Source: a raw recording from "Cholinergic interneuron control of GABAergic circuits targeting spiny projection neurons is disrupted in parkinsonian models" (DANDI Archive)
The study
The authors ask how striatal cholinergic interneurons, which release acetylcholine, act on GABAergic interneurons that regulate spiny projection neurons, and compare healthy mice with mouse models of Parkinson's disease.

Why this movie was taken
It is one of many repeated trials collected to measure electrically evoked acetylcholine release in control and model mice; it was not chosen for what it shows and may be uneventful. This is a control mouse (C57BL/6 male; mouse 3, slice 1, field 2, trial 3). Live 280 µm sagittal striatal slice, two-photon imaging at 920 nm of GRAB-ACh3.0, a membrane sensor that brightens when it binds extracellular acetylcholine. Left: fluorescence, fixed contrast. Right: dF/F against the 3 s before the pulse, black -20% to white +150%. The field is a disc 50 µm across (0.13 µm raw pixels, enlarged 3x); black corners and central dot are unscanned. 179 frames, about 0.05 s apart, 0 to 9.145 s. One electrical pulse is logged at 4.95 s, from a bipolar electrode outside the field. Frames are smoothed in space and over three frames in time, blurring fast changes and fine detail; fine flicker is photon noise. Motion and bleaching are uncorrected. Any drug treatment is not given here.

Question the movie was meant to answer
Does sensor fluorescence change around the pulse, and if so, when, where and for how long?

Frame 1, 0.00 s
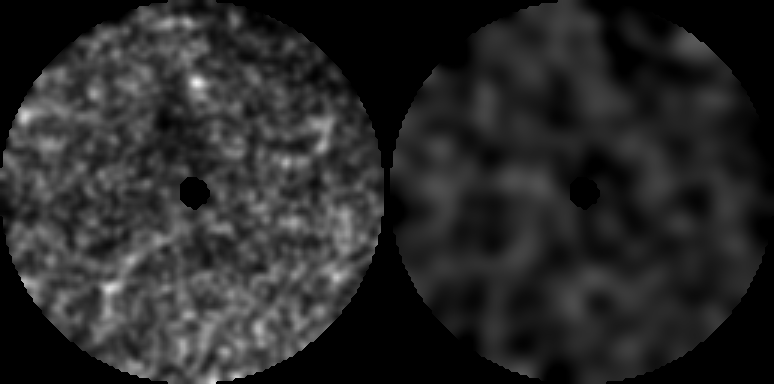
The striatal neuropil here is at rest, with GRAB-ACh3.0 reporting whatever acetylcholine bathes the membranes that carry it. Dim, mottled sensor fluorescence fills the field, as expected of densely packed fine dendrites, axons and perhaps glial processes. One thin, brighter strand probably marks a labelled neurite, and a darker patch near the centre may be a cell body or another structure without sensor membrane.

Cholinergic interneurons are only a few percent of striatal neurons, but their axons branch enormously. From other work, many fire spontaneously in slices, each spike releases acetylcholine from numerous varicosities, and acetylcholinesterase clears it quickly. The transmitter acts on muscarinic receptors and on nicotinic receptors, including those on GABAergic interneurons that inhibit spiny projection neurons. The sensor is built on a muscarinic receptor, so it shows acetylcholine reaching membrane, not spikes or the downstream GABA response.

The coming pulse should depolarise local axons, cholinergic ones among them, and test how much they release together and how long it lasts. For now, dF/F sits near zero with weak, scattered patches that photon noise can explain. This fits steady tone or little acetylcholine; a normalised signal cannot tell which.

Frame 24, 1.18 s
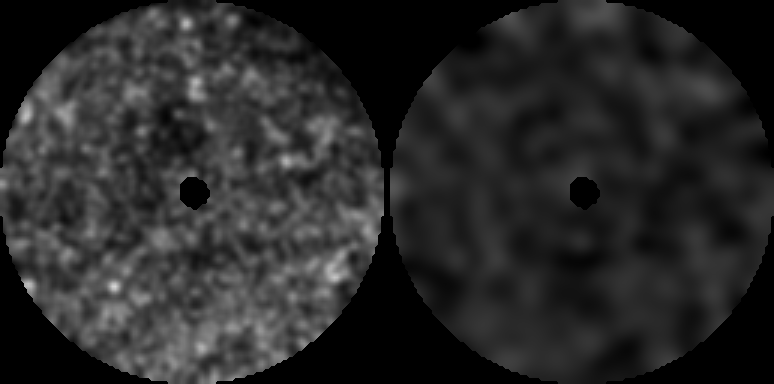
The neuropil stays at rest: over this first second no rise or release event appears at the sensor membranes. The faint dF/F patches change place from one sample to the next without growing or spreading, so they look like photon noise rather than release sites. The field as a whole is not quite level, however. Against the 3 s just before the pulse it starts about 4% high and has slipped to about 3% by the end of this interval. Slow bleaching of the sensor is the likeliest cause, because other control fields dim in the same way from the start of recording; a small fall in cholinergic tone would look the same.

Spontaneous spikes in single cholinergic interneurons could still be releasing acetylcholine here. Small, local, quickly hydrolysed amounts would probably be lost in this noise and smoothing, so the quiet argues only against a large, synchronous release.

The dark patch and several bright puncta hold their positions, which supports real tissue structure: probably a soma or other profile lacking sensor membrane, and small membrane-rich processes. The strand I called a neurite is less certain, since its length fades in and out while the punctum along it persists.

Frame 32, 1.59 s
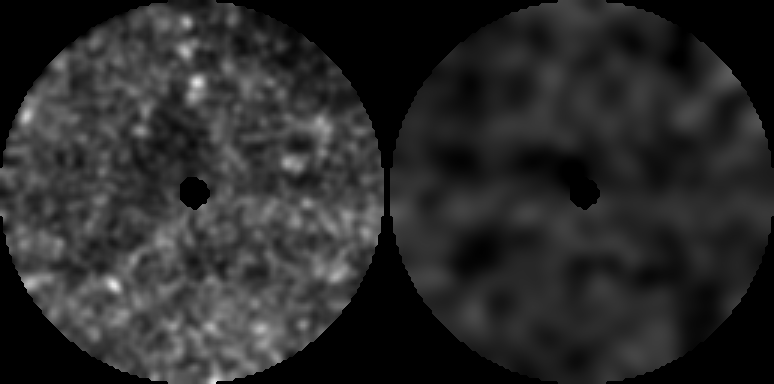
The neuropil is still at rest, with no rise in acetylcholine across the field and no local spot that brightens and spreads as a release event might. The one patch that holds for more than a moment is a small dip in dF/F beside the unscanned centre, present from about 1.39 s and changing shape through 1.59 s. It borders the dim profile that may be a soma, where little sensor makes the ratio noisy. A slight tissue or focus shift bringing more of that profile into the plane could also lower it. A pause in cholinergic firing is a weaker explanation, because overlapping axonal arbors should lower any shared tone more widely, and the surrounding neuropil stays near baseline.

The thin strand leading to the persistent punctum is clearer again around 1.54 s, in the same place, so a labelled neurite lying near the edge of focus now seems more likely than my last note allowed.

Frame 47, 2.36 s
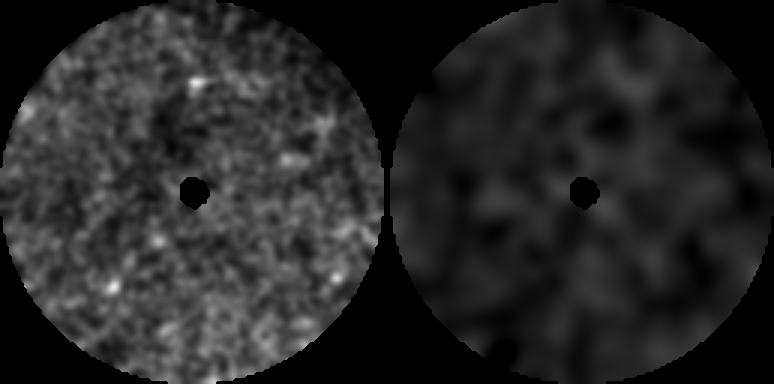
The striatal neuropil stays at rest, with no spreading or field-wide rise in acetylcholine. From 1.95 s the recording is inside the 3 s reference window, so an average dF/F near zero is now partly built in. The field still drifts gently down across that boundary, from about 2.5% above the reference at 1.2–1.6 s to about 1% after 1.95 s. This continues the slow dimming already seen, without a step. It fits gradual bleaching of the sensor better than a change in cholinergic firing, which would be unlikely to run so smoothly, but this signal cannot exclude slowly falling tone.

The dip I noted beside the unscanned centre is gone by 1.75 s. Similar dips come back at shifting positions around 1.95 and 2.11 s, then fade by 2.26 s. That weakens a lasting focus shift or a firing pause, and favours photon noise where the dim profile carries little sensor.

The strand to the lower punctum shows again at 1.95 and 2.11 s along the same line, supporting a fine neurite at the limit of detection. Its flicker is no evidence of release.

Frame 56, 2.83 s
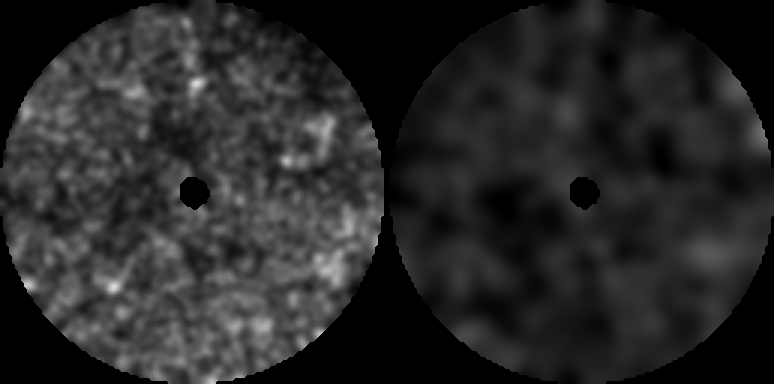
The neuropil remains at rest about 2 s before the pulse, with no coordinated rise in acetylcholine. Weak patches of higher dF/F appear at the rim at 2.47–2.52 s, are largely gone by 2.57 s, and return there at 2.77–2.83 s, when another forms over the membrane-rich cluster further down the same side. Spontaneous release from a few varicosities could look like this. However, the patches are barely above the flicker elsewhere, and the rim ones lie where the sensor signal is dim and the ratio noisy, so I would not call them release.

The resting structure is becoming easier to read. The neurite to the lower punctum shows well at 2.47 and 2.67 s, strengthening that identification. Two puncta on the opposite side of the field look joined into a hook by 2.67–2.83 s, probably one curved process around a sensor-poor profile. Its intermittent visibility fits sparse photons or slight focus changes better than growth, which would be far too slow.

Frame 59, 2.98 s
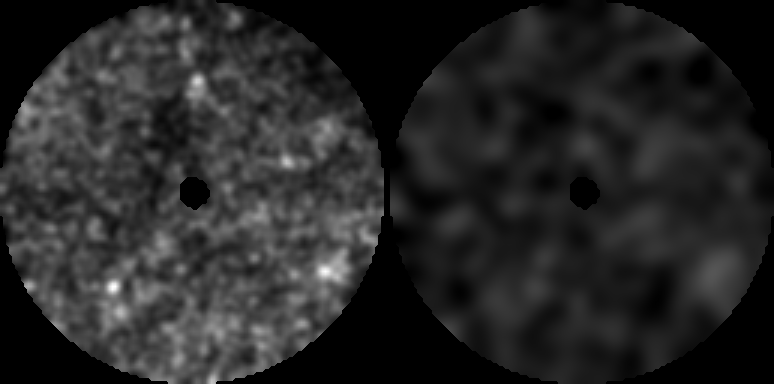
The neuropil as a whole stays at rest, but the sensor over and beside the membrane-rich cluster near the rim brightens in a way the flicker elsewhere does not. The patch noted at 2.83 s grows through each sample, until by 2.98 s the tissue across about 4 µm is some 40% above its usual fluorescence. Because the first and last of these samples share no raw frames after three-frame smoothing, a single noisy frame cannot explain it, so I dismissed this patch too readily.

Spontaneous acetylcholine release from a few nearby varicosities is now a serious possibility. The brightening is centred just beside the cluster's resting punctum and takes in the membrane around it, as transmitter released locally would, instead of merely sharpening one bright point. A slight focus change is less convincing. The hook-shaped process and the neurite dim by no more than their ordinary flicker, and the rest of the tissue keeps its pattern. A sensor-rich process moving locally through the plane remains possible. The brightening stays local and does not travel into the wider neuropil. Whether it decays as evoked acetylcholine would is the next test.

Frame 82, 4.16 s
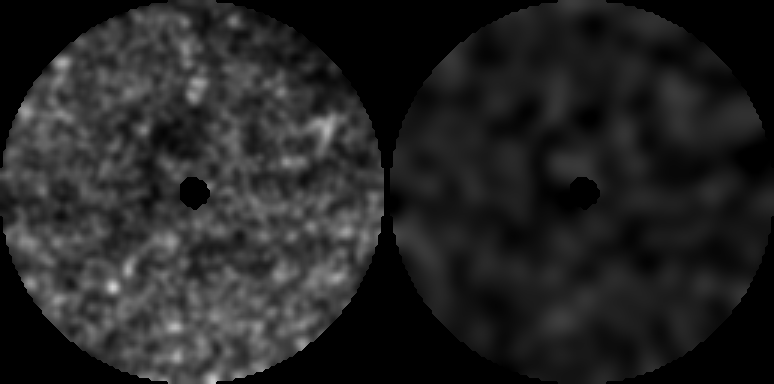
The neuropil stays at rest, and the one clear local signal has died away. The sensor over and beside the membrane-rich cluster is still about 30% raised at 3.19 s, roughly halves in the next sample and is back within the flicker by 3.29 s, without returning or spreading. A rise and fall within about half a second would suit a little acetylcholine released by a few varicosities and then cleared. Photon noise alone is now unlikely, since no other patch in these seconds is as strong and as lasting, but one episode cannot prove release.

The focus explanation is also less secure: the hook-shaped process is clear at 3.19 s while the cluster is still bright, so the two do not trade places. A small local movement remains possible.

The hook reappears along the same curve at 3.60–3.96 s, supporting a real sensor-bearing process, before its inner end dims at 4.16 s. Weak patches near the presumed soma at 3.75 and 4.16 s differ in position and look like noise. With about 0.8 s to the pulse, the field shows no shared rise, only a continued slow dimming of about 1% per second that is probably bleaching.

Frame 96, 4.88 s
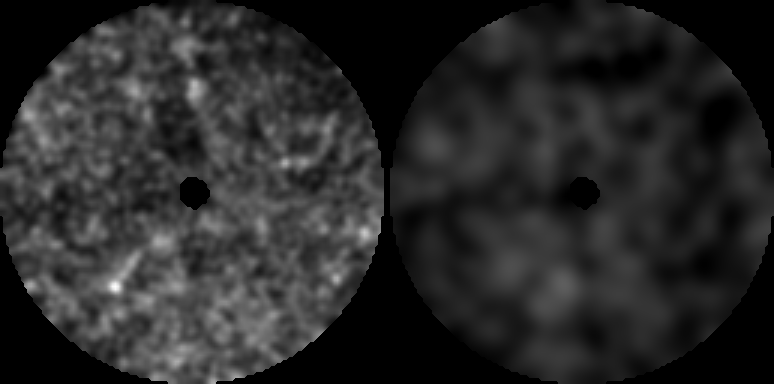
The neuropil stays at its resting acetylcholine level through 4.78 s, with patches of dF/F that change place from sample to sample. At 4.88 s the sensor looks slightly brighter across much of the field, most clearly in the neuropil around and beside the neurite to the lower punctum. That is broader than the earlier flicker, but still weak and seen in only one sample.

The label precedes the logged pulse, so this should not be read as acetylcholine rising before stimulation. Three-frame smoothing can draw in the next raw frame, whose scan may include the pulse, so the first release could be leaking backward in time. A chance fluctuation or spontaneous cholinergic activity is also possible. Evoked release should grow over the next few samples, whereas noise should vanish.

The neurite is a continuous line at 4.88 s after being faint at 4.52–4.62 s, and the hook persists in place, so there is no sign of a large tissue shift before the pulse.

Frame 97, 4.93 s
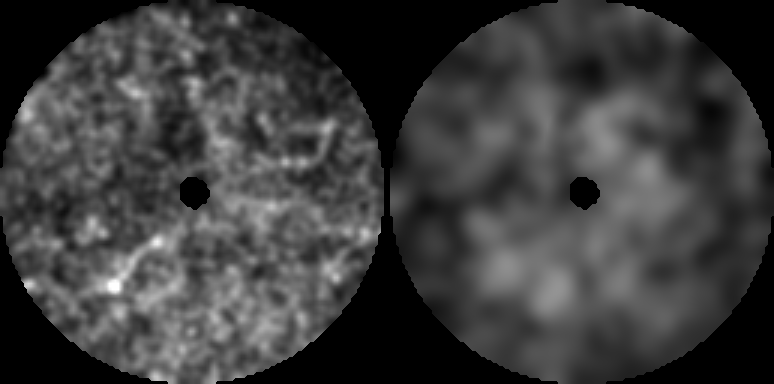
Acetylcholine is now rising through much of the neuropil, as expected if the pulse has made many cholinergic axon branches release together. The weak brightening at 4.88 s has grown instead of vanishing, and dF/F averages about 27%, with roughly 40–50% over the inner field and higher patches, well above the earlier flicker. That makes chance noise unlikely. The label precedes the logged pulse by about 0.02 s, but a frame takes about 0.05 s to scan, so the pulse probably falls within this scan, and smoothing also blends in the next one. I read this as the start of the evoked response.

The rise is strongest around the centre and beside the neurite to the lower punctum, and weakest all around the rim, at about 16%. This inner-first order need not mean that acetylcholine appears first in the middle. The same pattern recurs in other control fields, as expected if each scan runs from rim to centre and the rim was read before the pulse. The presumed soma shows no clear lag once its dimness is allowed for. The neurite brightens in place, probably because its sensor is binding acetylcholine, while the hook only recovers from a dim spell to its resting level. Direct axonal excitation is the likeliest trigger; recruitment through other inputs cannot be excluded.

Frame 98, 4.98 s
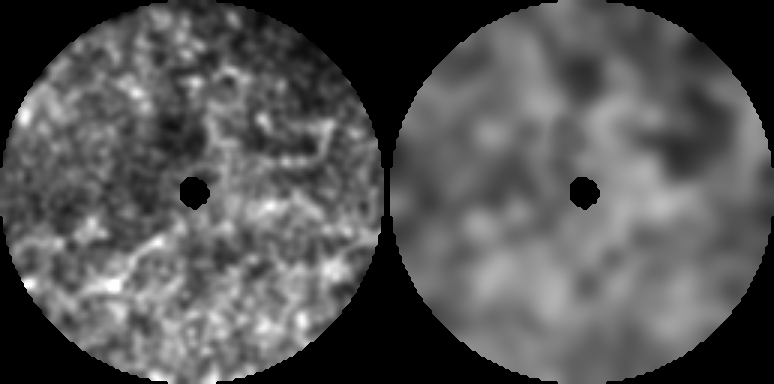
Evoked acetylcholine now reaches sensor membrane across nearly the whole neuropil. Within one sample average dF/F has doubled to about 55%, with most places between 30 and 80% and the highest patch near 100% between the centre and the hook. The rim, which lagged, has joined in at nearly 50%. No front crosses the field from one side, and the remaining difference between centre and rim fits the order of scanning. That suits many varicosities releasing almost together better than diffusion from one source, although this sampling could hide a fast wave. The continuing climb probably combines acetylcholine spread and sensor binding with temporal smoothing, so release itself may already be over.

The presumed soma looks low in dF/F, but dim tissue is damped there; its own fluorescence has risen by a similar fraction to the neuropil around it, with large noise and some neuropil light mixed in. The hook behaves differently: its fluorescence gains only about 15%, against about 60% around it. Its sensor may be inside the cell, out of acetylcholine's reach, or part of its light may not come from working sensor; sparse local release is also possible. The neurite to the lower punctum still holds its place, arguing against a large shift.

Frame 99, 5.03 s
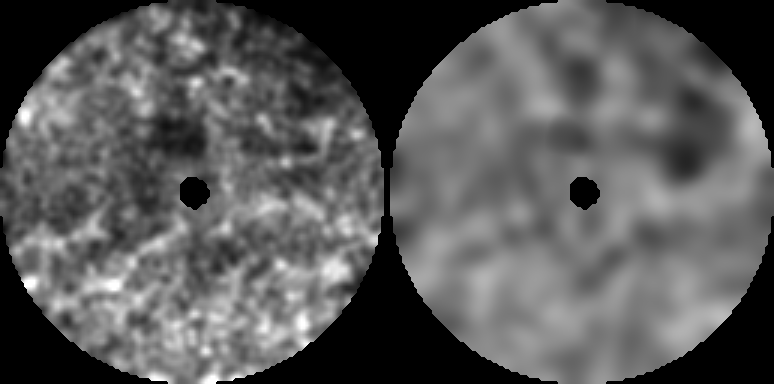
The acetylcholine signal is nearing a plateau: after the steep climb in the previous sample, sensor across most of the neuropil gains only a little more and becomes more even. Average dF/F is now about 60%, with most places between 40 and 80%, and the rim has reached the same level as the centre while some earlier hot patches have softened. Much of this evening-out is expected now that every part of the field has been scanned after the pulse. Acetylcholine spreading the short distances between varicosities may add to it as sensor binding approaches its peak, and hydrolysis by acetylcholinesterase has not yet visibly won.

The presumed soma stands out as a low-response island, but damping of dim tissue deepens it; its fluorescence has still risen by about 40%, perhaps partly from neuropil above and below. The bright hook and the puncta just beyond the soma respond least, gaining only about 15%. The hook's lower limb keeps its resting brightness and loses contrast because the surrounding neuropil brightens, so it need not have left focus. Intracellular sensor or light that does not respond to acetylcholine would explain this. The neurite is less continuous, but its punctum stays in place and brightens by nearly half.

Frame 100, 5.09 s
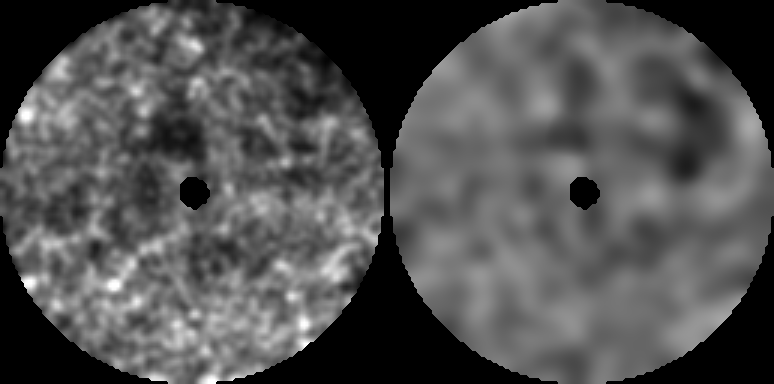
Acetylcholine at the sensor membranes has passed its visible peak and is starting to fall, only about 0.1 s after the pulse. Average dF/F drops from about 60% to 50%, with most neuropil now between 30 and 65%, and the decline appears on every side of the field together, so a local focus change is unlikely to explain it. What I called an approaching plateau was therefore a brief crest, with smoothing probably flattening its true height.

A single pulse probably triggered one short round of release, and with no further release to match it, acetylcholinesterase and dilution now win. Sensor unbinding takes time, so free acetylcholine may be falling faster than this signal. Autoreceptor inhibition of release could contribute but cannot be seen here.

The presumed soma stays low, and the hook region remains nearest baseline. The neurite to the lower punctum is again a continuous line in place, which argues against large tissue movement.

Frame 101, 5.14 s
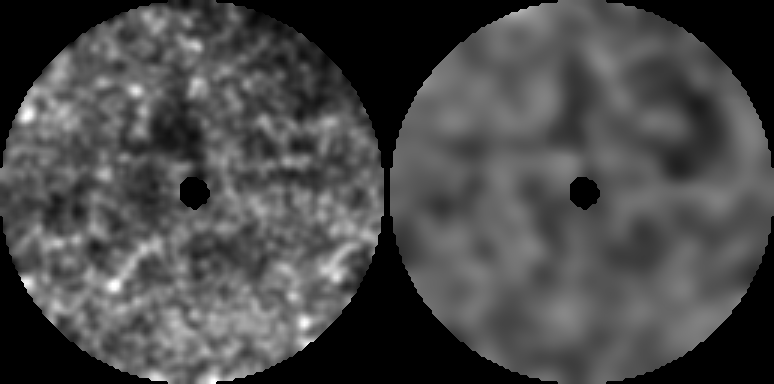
Acetylcholine signalling keeps fading across the neuropil, so the turn seen at 5.09 s was a real decline and not one noisy sample. Sensor dF/F falls again, from an average of about 50% to 41%, with most places between 25 and 55%, and drops on all sides of the field together. That fits clearance at many sites better than transmitter leaving through one edge. In other striatal slices, a compound that inhibits acetylcholinesterase lengthened single-pulse signals from this sensor (PMC13449880), so hydrolysis probably takes part here. The neuropil is still well above baseline, either because some acetylcholine remains or because the sensor is slow to release it.

The signal is patchier as it falls, with weaker spots beside the presumed soma and on the far side of the neurite. Local clearance could differ, but photon noise stands out more as the response shrinks.

The low-response region near the hook is an arc around a patch that does respond, and much of it follows the hook's own limbs. The hook stays close to its resting brightness, so a process that has left focus is a weaker explanation than one whose sensor acetylcholine cannot reach.

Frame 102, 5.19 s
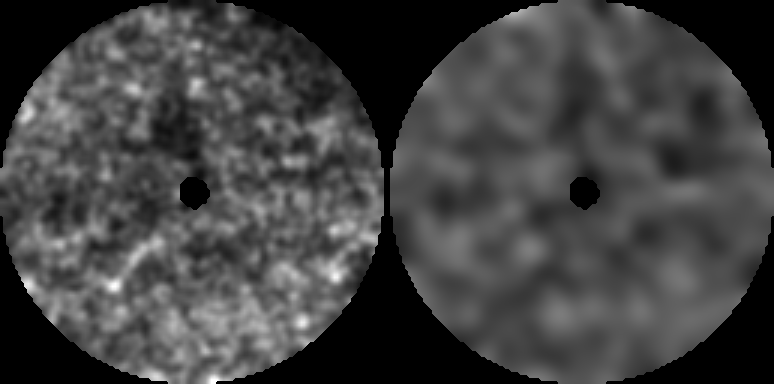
Acetylcholine signalling is still falling across the whole neuropil, with sensor dF/F down from about 30–55% to roughly 20–45%. The signal has lost about half its crest height within some 0.15 s. This is the sensor's decay, so free acetylcholine may have cleared faster. No site rebrightens and spreads, so there is no sign of a second round of release, such as rebound firing of cholinergic interneurons.

One small patch over the neurite to the lower punctum fades less than its surroundings, and the neurite is still a clear line. Lingering acetylcholine or more sensor membrane there could explain it. However, neighbouring samples share raw frames, so noise could also persist this long.

The low-response arc near the hook breaks into two spots, and the presumed soma stands out less. The falling neuropil is approaching their level, which reduces the contrast without requiring a response from either structure.

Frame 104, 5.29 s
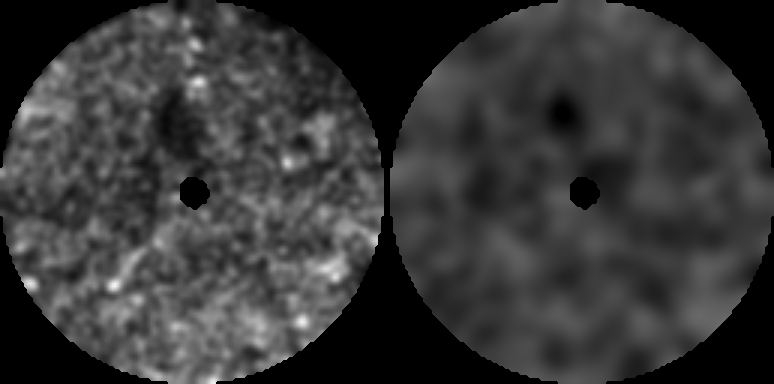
Acetylcholine signalling has now decayed most of the way back to rest. Sensor dF/F falls from about 20–45% to roughly 10–30% across the neuropil, perhaps a third of the crest about 0.25 s after it. The neuropil on all sides keeps dimming together with no new rise, which continues to fit one round of release followed by distributed hydrolysis, although sensor unbinding may now set much of the visible pace.

The patch over the neurite weakens at 5.24 s and leaves only a faint, displaced band by 5.29 s, so lingering acetylcholine there is not supported. At the presumed soma's edge, one spot dips to or below baseline. Sparse sensor and photon noise, or a slight focus shift, explain that better than a local loss of acetylcholine.

The hook's puncta stand out again because the surrounding neuropil dims; the hook itself stays about 5% above its resting brightness, as it has since the decline began. Its return to view is therefore recovering contrast, and gives no sign of a focus change.

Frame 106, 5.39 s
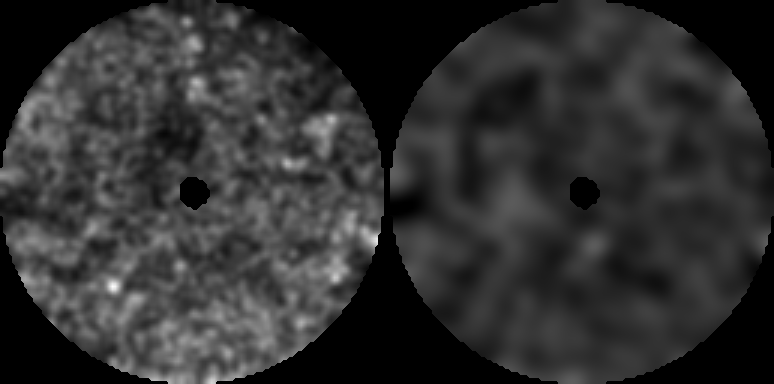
Acetylcholine signalling in the neuropil is approaching rest, and the fall is now slower per sample than just after the crest. Sensor dF/F slips from about 10–30% to roughly 0–20% across most of the field, some 0.35 s after the crest. A flattening tail is expected as little transmitter remains; it could reflect residual acetylcholine, slow sensor unbinding or both.

The remaining signal is uneven. The dip at the presumed soma's edge is gone by 5.34 s, which supports noise there. A curved band of neuropil beyond the soma stays near baseline at 5.34 and 5.39 s, while a weak patch between it and the centre stays higher. Faster local clearance is possible, but these samples share raw frames and the differences are close to flicker, as is a new dip in the dim rim.

The neurite is clear at 5.34 s, then fades at 5.39 s while its punctum persists, as it did at rest, so its fading need not mean that acetylcholine has left it.

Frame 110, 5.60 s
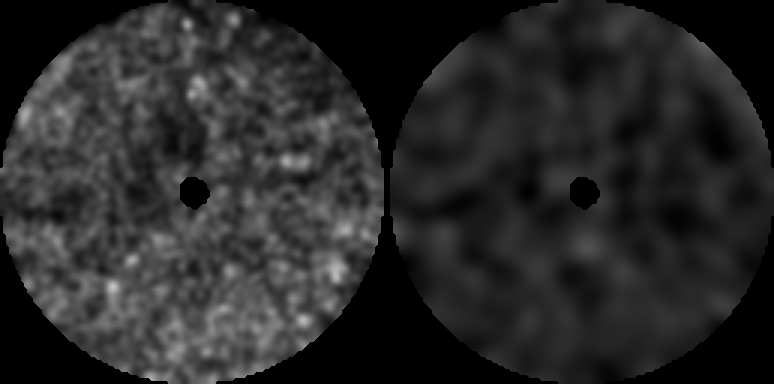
Acetylcholine signalling in the neuropil has returned almost to rest about 0.65 s after the pulse. Sensor dF/F slips from roughly 0–20% to about 0–10% over most of the field, and the remaining patches resemble the pre-pulse flicker. The slow final approach after a quick initial fall fits one round of release, with a small remnant of acetylcholine or slow sensor unbinding forming the tail. No spreading rise suggests a second release.

The unevenness I considered as possible local clearance has not lasted: the patch between the soma and the centre fades, and the curved band beyond the soma loses its outline, so noise is the better reading. A dip between the centre and the hook, deepest at 5.50 s, shrinks by 5.60 s; one noisy raw frame shared through smoothing could produce it. Another dip at 5.60 s lies where the hook's outer limb dims, so focus or noise explains it better than acetylcholine falling below its resting level.

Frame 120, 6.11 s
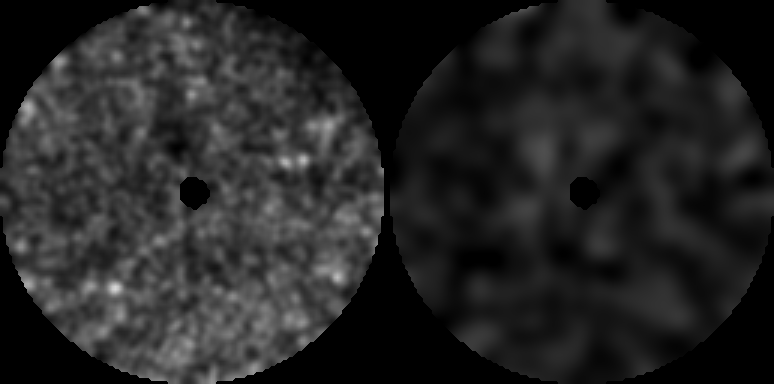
Acetylcholine signalling in the neuropil has settled back to rest within this trial's sensitivity, about 1.15 s after the pulse. The small remnant seen at 5.60 s merges into flicker, with no second rise. The field average comes to lie about 2% below the reference, close to where it stood just before the pulse. The slow dimming seen before stimulation, probably bleaching, accounts for that without a real undershoot. Any rebound or pause in cholinergic firing would therefore have to be too weak or too local to detect, and there is no sign of sensor left occupied by acetylcholine.

The hook's outer limb returns by 5.70 s, so its dimming was transient. By 6.01 s the hook nearly closes into a ring several micrometres across, and dF/F rises weakly along the same outline before it breaks up by 6.11 s. Noise or slight focus change explains this better than release. The shape suggests sensor-bearing membrane around a small profile, making my single curved process less certain.

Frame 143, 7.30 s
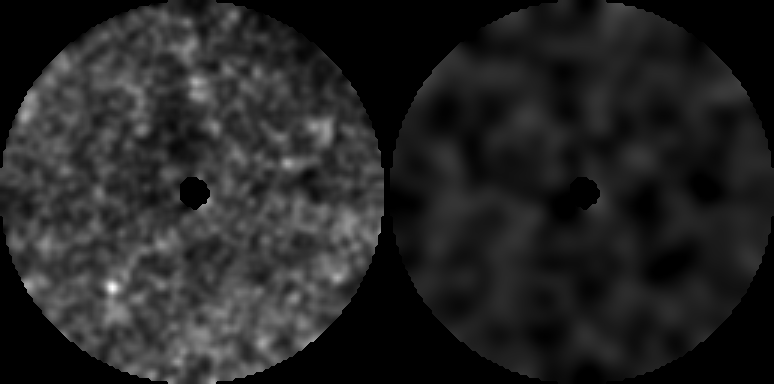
The neuropil stays at rest from about 1.2 to 2.35 s after the pulse, so the acetylcholine response remains a single transient. Sensor dF/F flickers around a level about 2% below the reference, with no late second rise. That level is nearly the one reached just before the pulse, so slow bleaching explains it better than a sustained fall in acetylcholine. Cholinergic interneurons may have resumed or continued spontaneous firing, but this signal would show only a large or widely shared change in release.

A weak patch beside the presumed soma at 6.11–6.32 s is replaced by dips there at 6.52 s, and later dips come and go near the centre. Sparse sensor and photon noise explain this reversal better than local release followed by depletion. The soma-like profile is again distinct at 7.09–7.30 s.

The hook is mostly an open curve at 6.52–7.30 s, so the ring at 6.01 s was probably a chance closure and a curved process regains support. The neurite's segments come and go around its persistent punctum, with no sign of large tissue movement.

